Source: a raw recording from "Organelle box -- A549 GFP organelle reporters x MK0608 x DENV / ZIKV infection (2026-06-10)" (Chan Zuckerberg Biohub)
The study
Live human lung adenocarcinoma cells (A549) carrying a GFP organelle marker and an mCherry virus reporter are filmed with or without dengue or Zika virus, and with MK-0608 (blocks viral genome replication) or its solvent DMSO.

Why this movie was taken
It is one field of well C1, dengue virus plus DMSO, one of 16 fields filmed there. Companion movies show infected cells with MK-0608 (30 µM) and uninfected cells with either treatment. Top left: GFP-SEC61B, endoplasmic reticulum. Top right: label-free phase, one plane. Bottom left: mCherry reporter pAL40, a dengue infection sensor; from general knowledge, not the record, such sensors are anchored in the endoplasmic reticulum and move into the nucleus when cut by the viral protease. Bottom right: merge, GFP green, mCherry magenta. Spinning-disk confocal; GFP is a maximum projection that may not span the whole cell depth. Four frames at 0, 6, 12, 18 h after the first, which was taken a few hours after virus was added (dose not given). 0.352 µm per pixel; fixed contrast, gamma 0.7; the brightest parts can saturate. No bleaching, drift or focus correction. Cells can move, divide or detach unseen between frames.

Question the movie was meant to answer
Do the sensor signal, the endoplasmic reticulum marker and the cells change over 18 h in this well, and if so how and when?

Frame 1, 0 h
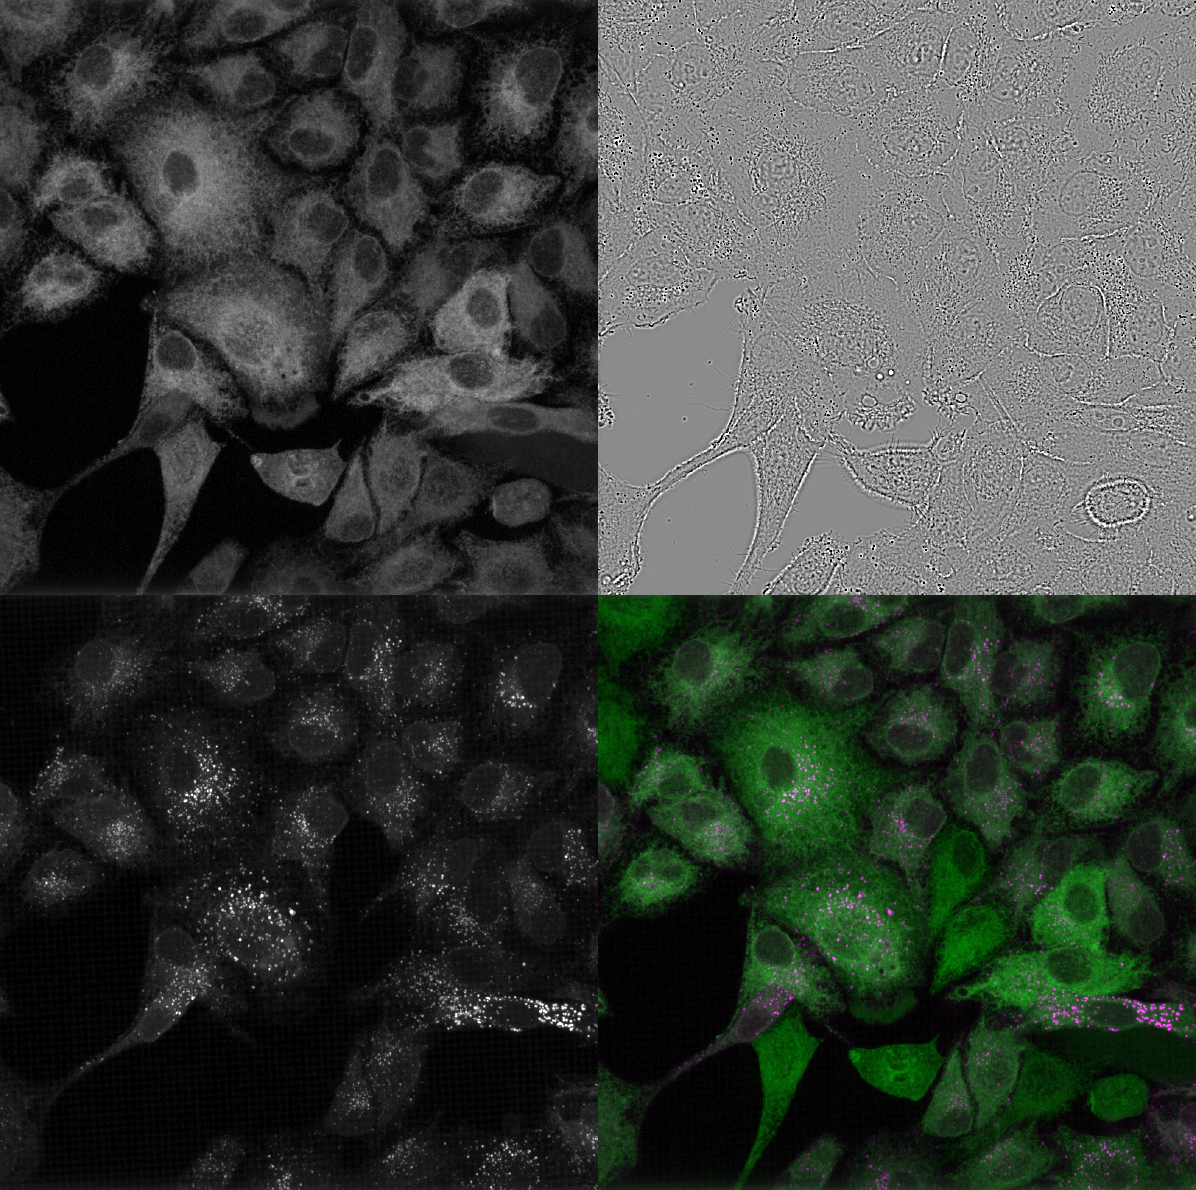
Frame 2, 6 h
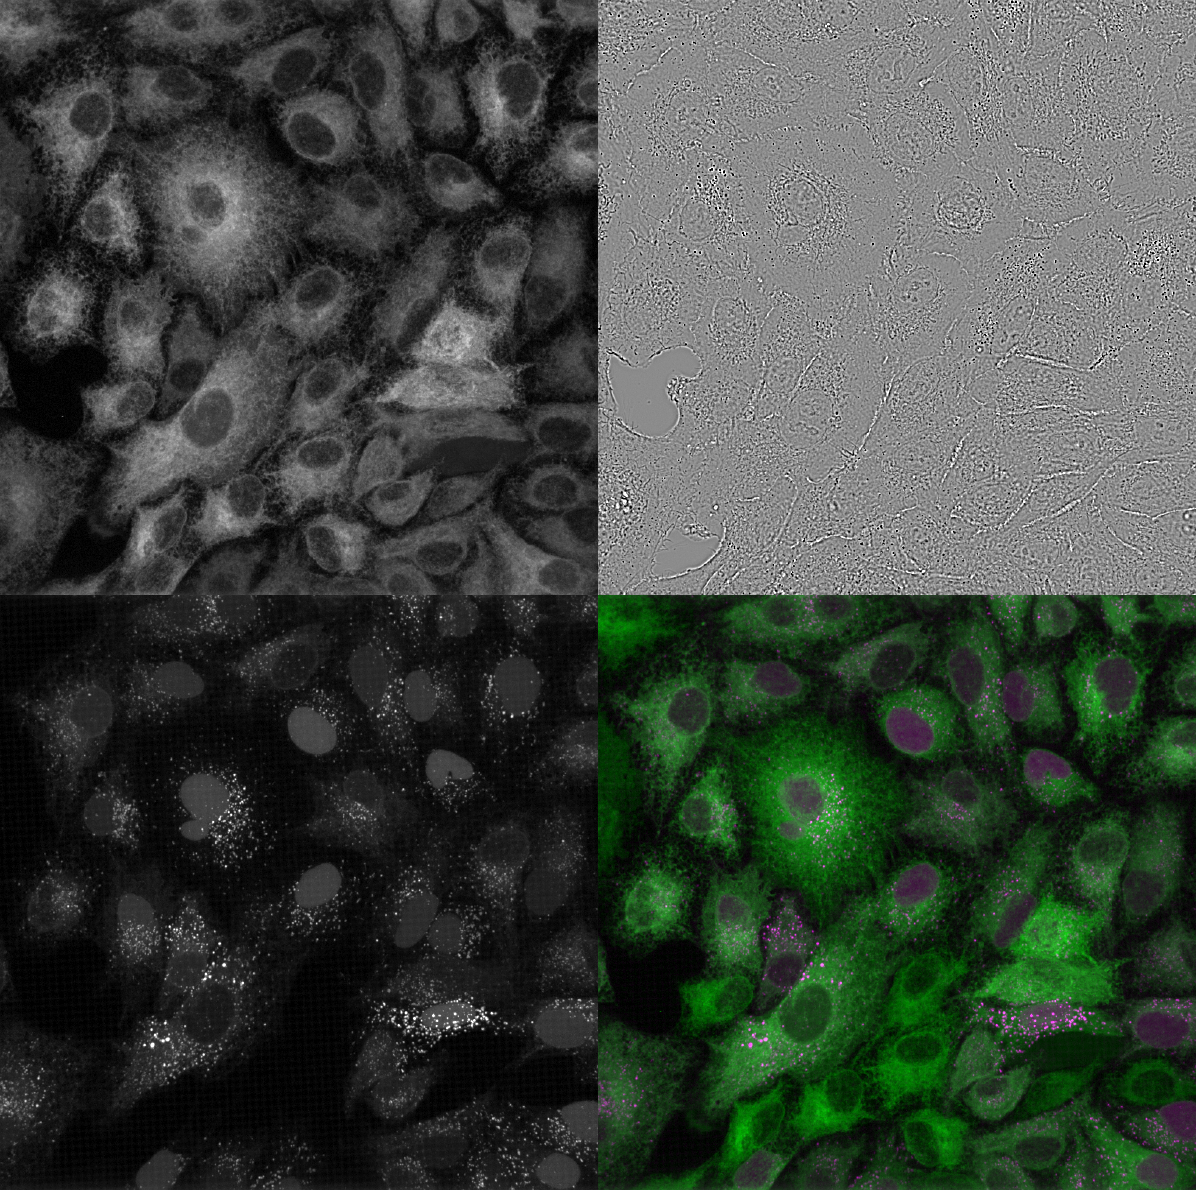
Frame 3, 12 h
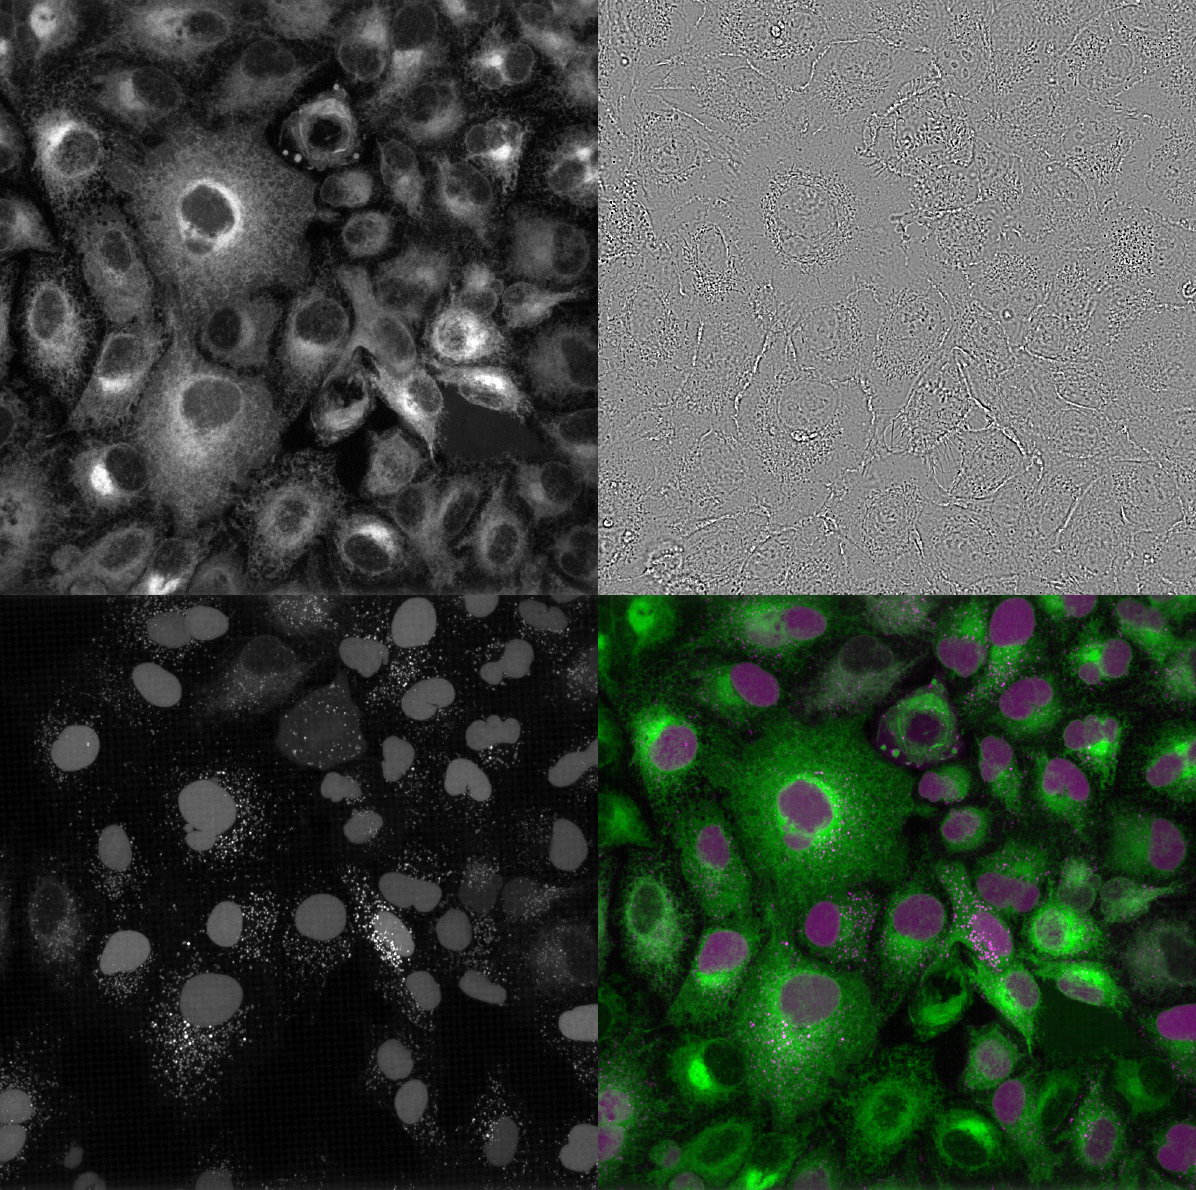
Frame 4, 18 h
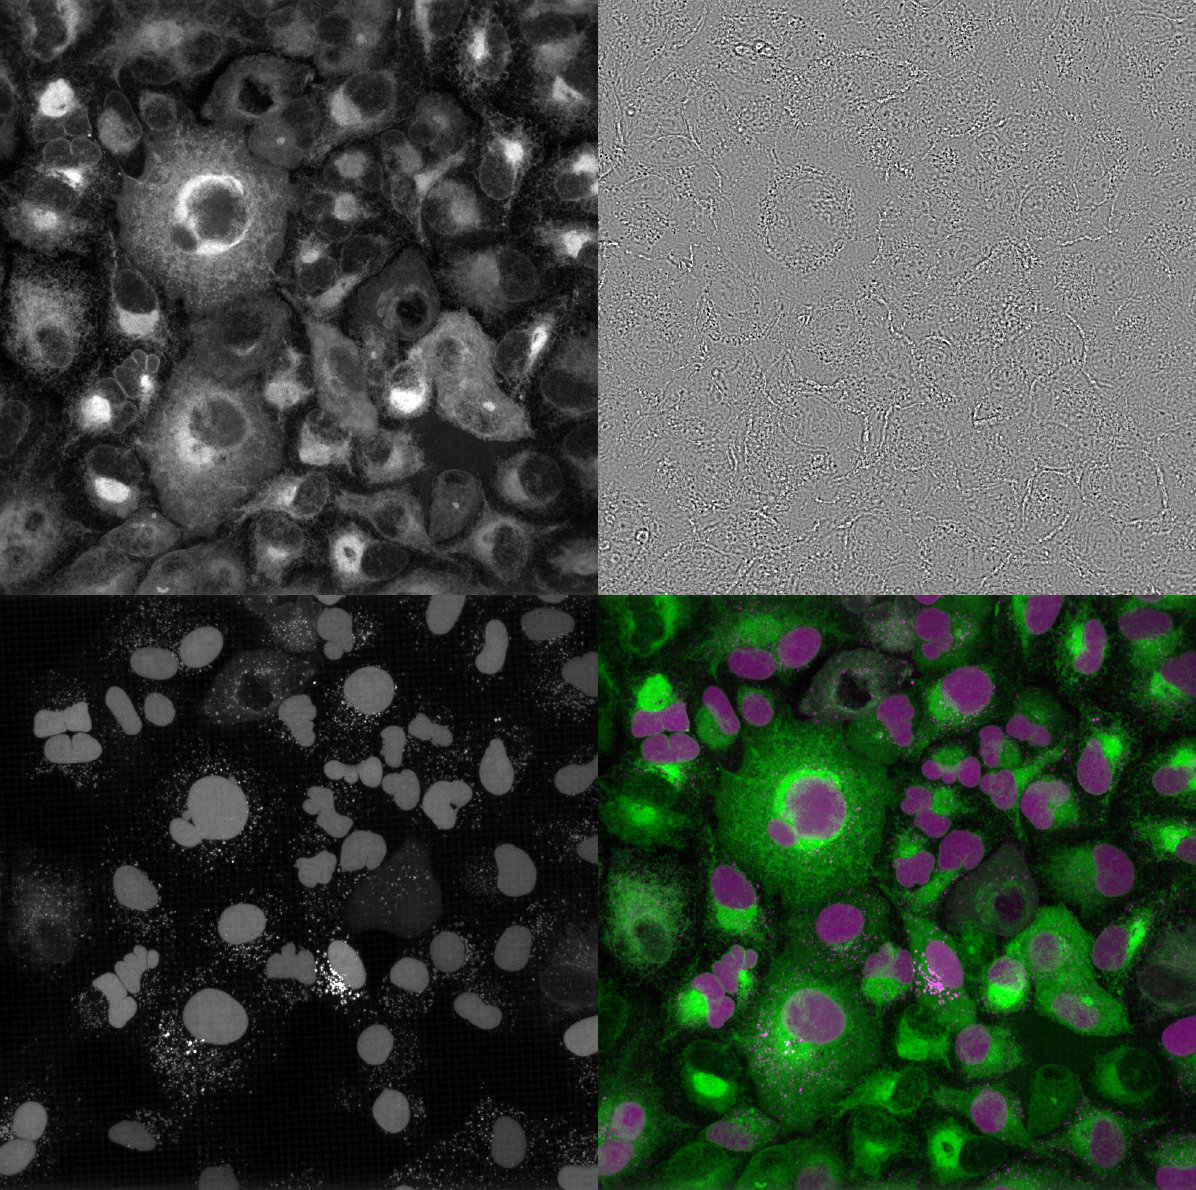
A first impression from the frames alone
Possible sister cells with lobed nuclei and ER masses at mirror-image outer poles. Seen: at 18 h the upper group has two multi-part, mCherry-filled nuclear clusters facing each other, with a SEC61B mass on the outer side of each. The lower group also has more than one SEC61B mass beside its lobed nuclei, but is less symmetric. One smooth nucleus lay at each site at 12 h. Inference: a converted cell may have divided, with the remodelled ER split between spindle poles and passed to both daughters, or rebuilt at each centrosome. If so, division could pass ready-made replication compartments to daughters, and ER bulk could hinder chromosome segregation. Division itself was not seen, and the two ER masses differ in size.

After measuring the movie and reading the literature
Dengue-sensor-positive cells probably divide, both with dense ER
At three sites, lung cells that had switched on a dengue sensor probably divided during the film and both presumed daughters had a dense clump of endoplasmic reticulum, but uninfected cells also show lobed nuclei in a mirror-image layout.

The first reader's description holds at both named sites; division was not filmed there. At 12 h each site has one smooth, sensor-filled nucleus with one dense SEC61B mass; at 18 h each has two lobed, sensor-filled clusters with an ER mass apiece. One of the two is a clean mirror (outward cosines 1.00, 0.96); the other is not (0.82, -0.39).

Division is the best explanation, inferred at both sites. Nuclear sensor totals rise 2.9- and 1.8-fold, against simple fragmentation, though a second cell arriving would do the same and lower-site area rises only 1.5-fold. Better evidence is one cell in field_C_1_11: faintly sensor-positive at 6 h, a dumbbell in apparent cytokinesis at 12 h, and at 18 h two touching lobed nuclei, each beside a compact ER mass. That is 3 hand-found sites, one with a division figure, all in one well and none tracked continuously.

The geometry is not specific to infection. In the uninfected DMSO field opened, one smooth nucleus at 6 h gives way to two bilobed facing nuclei with outer ER at 12 h, a second such pair appears at 18 h, and lobed nuclei exist from the start. Pole-side ER inheritance is established (PMC13337110). So nothing here supports ER bulk hindering chromosome segregation; a smaller effect on lobing is untested.

Infection may add density. Masses are about 8 times the field median in the main pairs and 4-5 times in the cytokinesis-derived pair, against 2-3 in two uninfected pairs. The smaller gap is narrow, all pairs were hand-picked, and the whole-frame GFP 99th percentile barely separates uninfected from infected fields (181 vs 183-207). Causation by dengue is therefore inferred, leaning on published perinuclear ER brightening (PMC9640912).

Whether dense ER is inherited as a compartment is untested. The one cytokinetic cell shows ER in both halves without two compact pole masses, and summed bright ER at the main sites roughly triples, favouring sharing or dispersal then regrowth. Saturation and maximum projection limit both measures; projection could alter apparent polarity, but hardly create two rimmed clusters seen in two channels.

The record has no paper. The nearest opened work films dengue ER expansion without division in the passages read (PMC9640912) or Zika-culture mitoses without ER (PMC5180086). What is left as new is their combination in a few cells. Minute-scale filming with a histone marker, then double-stranded RNA staining, would settle it.

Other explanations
1. Unrelated neighbours moved together: about 13%. For: 6 h gaps, motile cells; rising sensor total also fits an added cell; lower sisters differ in sensor and shape. Against: same change at 2 sites, and the cytokinesis figure elsewhere.
2. One nucleus fragmented without mitosis: about 5%. For: lower-site area rises only 1.5-fold. Against: total sensor up 1.8-2.9-fold, two separate clusters and two ER masses. Mis-segregation within a division is not excluded.
3. Dengue or ER bulk deforms daughter nuclei: about 10%, untested. For: the lower clusters have many lobes. Against: uninfected lobed nuclei from 0 h and lobed facing pairs; lobed nuclei at 0 h in an infected field before ER condensed. No fair lobe count was possible.
4. Pre-formed ER mass split and passed to both daughters: about 25%, untested. For: parent and daughter masses. Against: in 1 of 1 cytokinetic cell ER fills both halves, brighter in one, without two compact pole masses.
5. Dispersal or sharing then regrowth: about 55%, untested. For: same cell, and summed mass about 3 times larger after division. Against: saturation and projection blur that sum.
Rivals 4 and 5 concern mechanism given division; the remainder is mixed.

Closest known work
NEAREST OPENED: PMC9640912 (passages read): live dengue protease reporter with an ER marker in U2OS. Same: reporter enters the nucleus as perinuclear ER brightens. Differs: no division or daughter cells in the passages returned for those words. Left as new: only the combination, sensor-positive dense-ER cells apparently dividing, at 3 sites.
PMC5180086 (passages read): Zika-infected neural progenitor cultures filmed dividing, with multipolar spindles, laggards, micronuclei. Same: division during flavivirus infection. Differs: virus, cell type, no ER followed.
PMC13337110 (passages read): ER gathers at centrosomes in mitosis and is shared about equally by telophase HeLa daughters. Same: pole-side ER inheritance. Differs: uninfected; our two main pairs are unequal.
Not opened, search abstract or opening only: PMC10754076 (flavivirus concentrates ER in a perinuclear replication compartment); PMC11915877 (JEV NS1 concentrates perinuclear ER); PMC13288479 (West Nile and Zika replication vesicles cluster beside the nucleus, including A549); PMC4350100 (nuclear lobulation after faulty post-mitotic reassembly). None of those excerpts mentions flavivirus ER passing through division.
Searches for division of infected cells with inherited ER found no match; many hits were off-topic, so this is weak evidence of absence.

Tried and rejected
Nuclear solidity as a lobing measure across wells: rejected, because in uninfected and early frames the mCherry mask catches rims and puncta, not nuclei. Whole-frame GFP percentile: does not separate uninfected from infected fields. Automatic pair test: merged the lower main pair and misassigns neighbours' ER, so only a weak population check. The crowd of small lobed nuclei at about x 310-410, y 150-290 in the main movie: parents not traceable. Candidate pairs in field_C_1_2 and field_C_1_10: ancestry ambiguous. Phase could not show a boundary between sisters.

